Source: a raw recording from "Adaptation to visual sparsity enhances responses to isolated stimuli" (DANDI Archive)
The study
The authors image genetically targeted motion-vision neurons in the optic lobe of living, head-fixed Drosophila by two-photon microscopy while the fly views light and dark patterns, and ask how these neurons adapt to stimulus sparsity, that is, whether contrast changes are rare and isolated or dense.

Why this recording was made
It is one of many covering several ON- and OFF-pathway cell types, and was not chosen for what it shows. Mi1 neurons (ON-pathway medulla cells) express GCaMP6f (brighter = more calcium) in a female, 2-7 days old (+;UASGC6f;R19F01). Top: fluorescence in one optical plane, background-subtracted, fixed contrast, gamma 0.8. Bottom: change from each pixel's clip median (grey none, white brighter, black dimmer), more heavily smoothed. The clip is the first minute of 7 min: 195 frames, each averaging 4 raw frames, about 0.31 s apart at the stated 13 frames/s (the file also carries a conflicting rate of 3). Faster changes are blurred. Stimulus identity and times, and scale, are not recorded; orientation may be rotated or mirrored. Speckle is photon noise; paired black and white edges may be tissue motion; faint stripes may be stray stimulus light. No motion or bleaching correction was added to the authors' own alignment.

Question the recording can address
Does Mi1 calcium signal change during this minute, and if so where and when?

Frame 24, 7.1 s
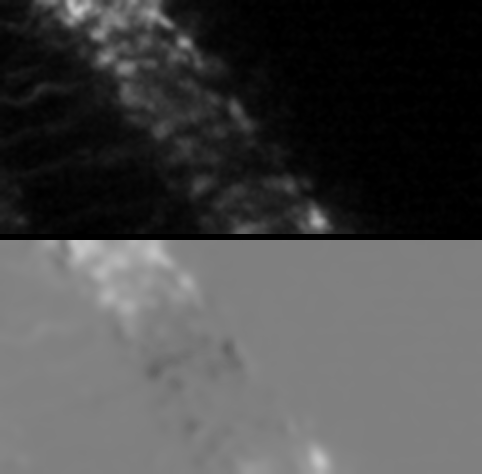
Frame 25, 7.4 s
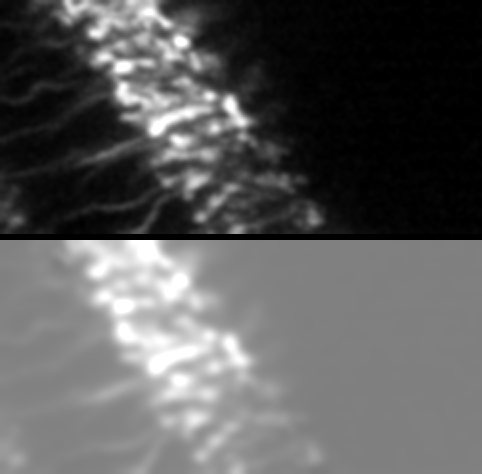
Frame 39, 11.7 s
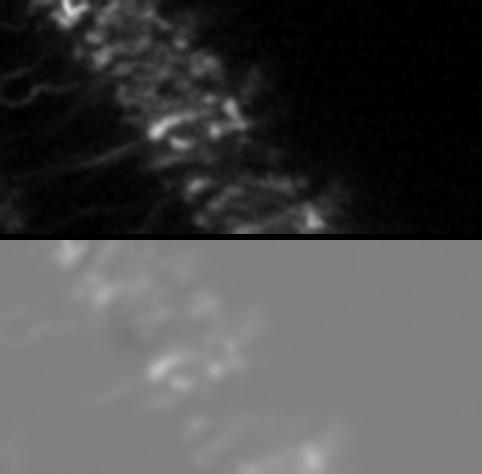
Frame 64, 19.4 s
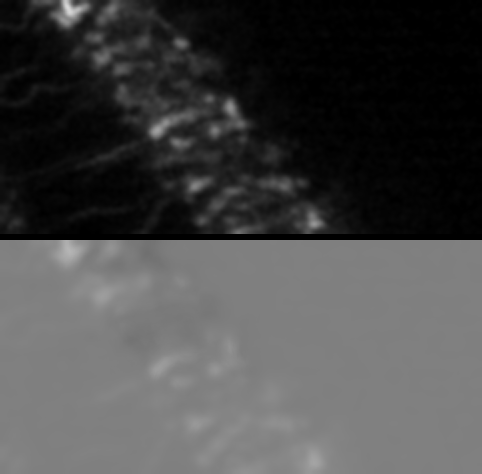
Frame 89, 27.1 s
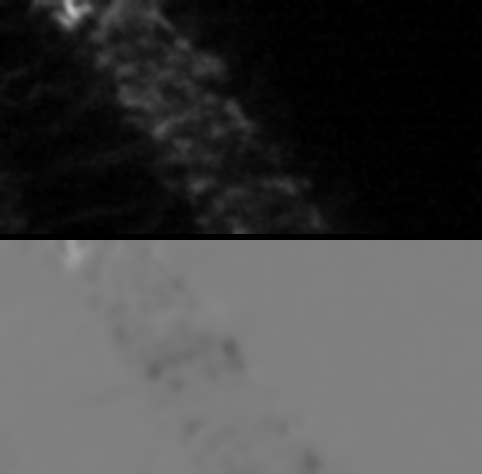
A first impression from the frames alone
Local Mi1 responses may keep a hidden beat of about 1.5 s, a quarter of the six-second wave interval. The noted times of local calcium rises fall close to quarter steps of the wave interval: 22.8 and 24.3 s after the 20 s wave; 28.6 s after the 25.8 s wave; 35.1 and 36.6 s after the 32 s wave; 39.1-39.4, 40.9, 42.5 and then the 44.0 s wave onset; 47.1 s, then less exactly 48.3 s; 53.2 and 54.8 s, then the 56.3 s wave. The sites differ each time, so this is not one cell oscillating. The notes treated these as unrelated local light increments. A shared beat would mean that waves and local responses belong to one timed sequence, for example four presentations per cycle of which only one reaches every column. An intrinsic rhythm reset by each wave is possible but less likely. The times come from earlier notes and the fit was made afterwards; 58.5-58.8 s fits poorly.

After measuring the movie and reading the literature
No hidden 1.5-second beat detected in Mi1 responses
Small local calcium rises in these fly visual neurons are real, but of 49 detected automatically between the large waves only 17 fell near quarter points of the wave interval (about 22 expected by chance), so the suggested hidden beat of about 1.5 seconds is not supported, although a weak one carried by a minority of events cannot be ruled out.

The decisive test, aligning events to the stimulus log over all 7 minutes, cannot be run: the log is not recorded and one minute, six wave intervals, is available.

Mi1 cells sit one per column in the fly medulla and brighten when their point of the visual field gets lighter. From 20 s, seven waves involve nearly the whole band at intervals of 5.5-6.8 s. Between them, small groups of arbors brighten for about a second at different places. Both are real. Do the small events keep a beat of a quarter of the wave interval?

They show no sign of it. The reader's thirteen times gather near quarter phases moderately (strength 0.51), but random times with the same count per interval and similar spacing match that in 13% of draws. Times chosen by eye fill a six-second gap with two or three separated events, which resemble quarters.

Automatic detection over 116 tiles placed 26 of 57, 17 of 49 and 11 of 35 events near a quarter phase at three thresholds, where chance gives 25.6, 21.6 and 15.2. Timing each tile from its own wave changed nothing. Two other Mi1 flies also lack the beat, and the three pooled give strengths of 0.03-0.10, p at least 0.57. The detector finds injected beats always when 70% of events carry them, in 75% of runs at half, and in only 42% at 30%. Self-correlation at 1.54 s is negative in six of six intervals, but short windows bias it negative, so it argues only against a full or majority beat.

Some results lean the other way: the reader's list, most events in the last interval (3 of 4 at the middle threshold), and one setting in one other fly (p=0.046, or 0.072 with the stricter null), whose phase is off the quarters. None survives the other settings. Frame averaging to 0.31 s cannot hide a 1.5 s spacing, but coarse sampling may make hand-picked times look regular.

In one other fly all eight waves from 13 s fall within 0.31 s of this fly's, and here seven of seven successive waves from 20 s reverse direction along the band, the last weakly. A to-and-fro stimulus would do this, with local light increments producing the local events; both causes are inferred, not tested. Inter-wave signals of the two flies correlate weakly (r=0.32, p=0.026), perhaps from a shared sequence or common build-up.

The nearest paper opened, PMC8371135, maps local responses in Tm9 and T5 with flashed bars and reports no such beat in the passages read. The record mentions none; the source paper was not found. Nothing new remains.

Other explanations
1) Four stimulus presentations per cycle, one reaching every column. For: reader's R4=0.51 and a few well-fitting times, and the last interval (3-4 of 4-5 events near quarters). Against: counts at chance (17 of 49, p=0.92), absent in two other flies and pooled. As the dominant timing: about 3%.
2) Weak quarter component in about 30% or fewer of events. For: not excluded; power 42% and autocorrelation cannot separate it from none. Against: no positive sign. About 5%.
3) Intrinsic rhythm reset by each wave. Against: no rhythm found; wave times shared between two flies. About 1%.
4) Another harmonic: main movie lowest p=0.106 (harmonic 6, one setting). rec_16123689 gives p=0.018 (uniform null) and 0.04 for harmonic 5 and 0.007 for harmonic 3 at tile level; methods disagree and over 100 tests were run, so treated as chance, not disproved.
5) A shared irregular stimulus sequence. Inter-wave population signals of two flies correlate r=0.32, p=0.026, 6 segments, but the lag profile is broad, so common build-up towards waves could give it; suggestive only.
6) Movement or display artefact. Against: localised bright groups without paired black and white edges in the 16 frames viewed; under 0.02% of top-panel pixels saturated in the main movie. No registration measurement was made.

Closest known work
Nearest opened: PMC8371135, keyword passages only: Drosophila T5 and its input Tm9 mapped with ON/OFF bars flashed 1 s on, 1 s off at shuffled positions, and 100 ms ternary noise. Same: local light or dark stimuli give local responses in columnar visual neurons. Differs: mainly Tm9 and T5, not Mi1; no band-wide waves or hidden beat in the passages read. Left as new: nothing, since the beat is not supported. PMC6845231 (not opened, abstract): ON selectivity; no rhythm. PMC13211874 (not opened, abstract): feedback neurons upstream of T4/T5; no rhythm. A search for rhythmic or spontaneous calcium activity in adult medulla neurons found no relevant match.

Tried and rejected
Harmonics 3-6; four thresholds; with and without near-band-wide events; global and tile-specific wave anchors; scan of beat periods 1.0-2.5 s; tile and population autocorrelation; pooled three-fly test; average rise rate by phase. The last has a main-movie bump near 0.44 and a smaller one near 0.65 of the interval, not at the quarter points, and intervals barely resemble one another (mean r=0.13). I first read the negative autocorrelation as strong evidence; simulation showed it is biased negative, so it now counts only against a full or majority beat. Cross-fly correlation r=0.32, p=0.026 not pursued because its broad lag profile fits slow build-up.

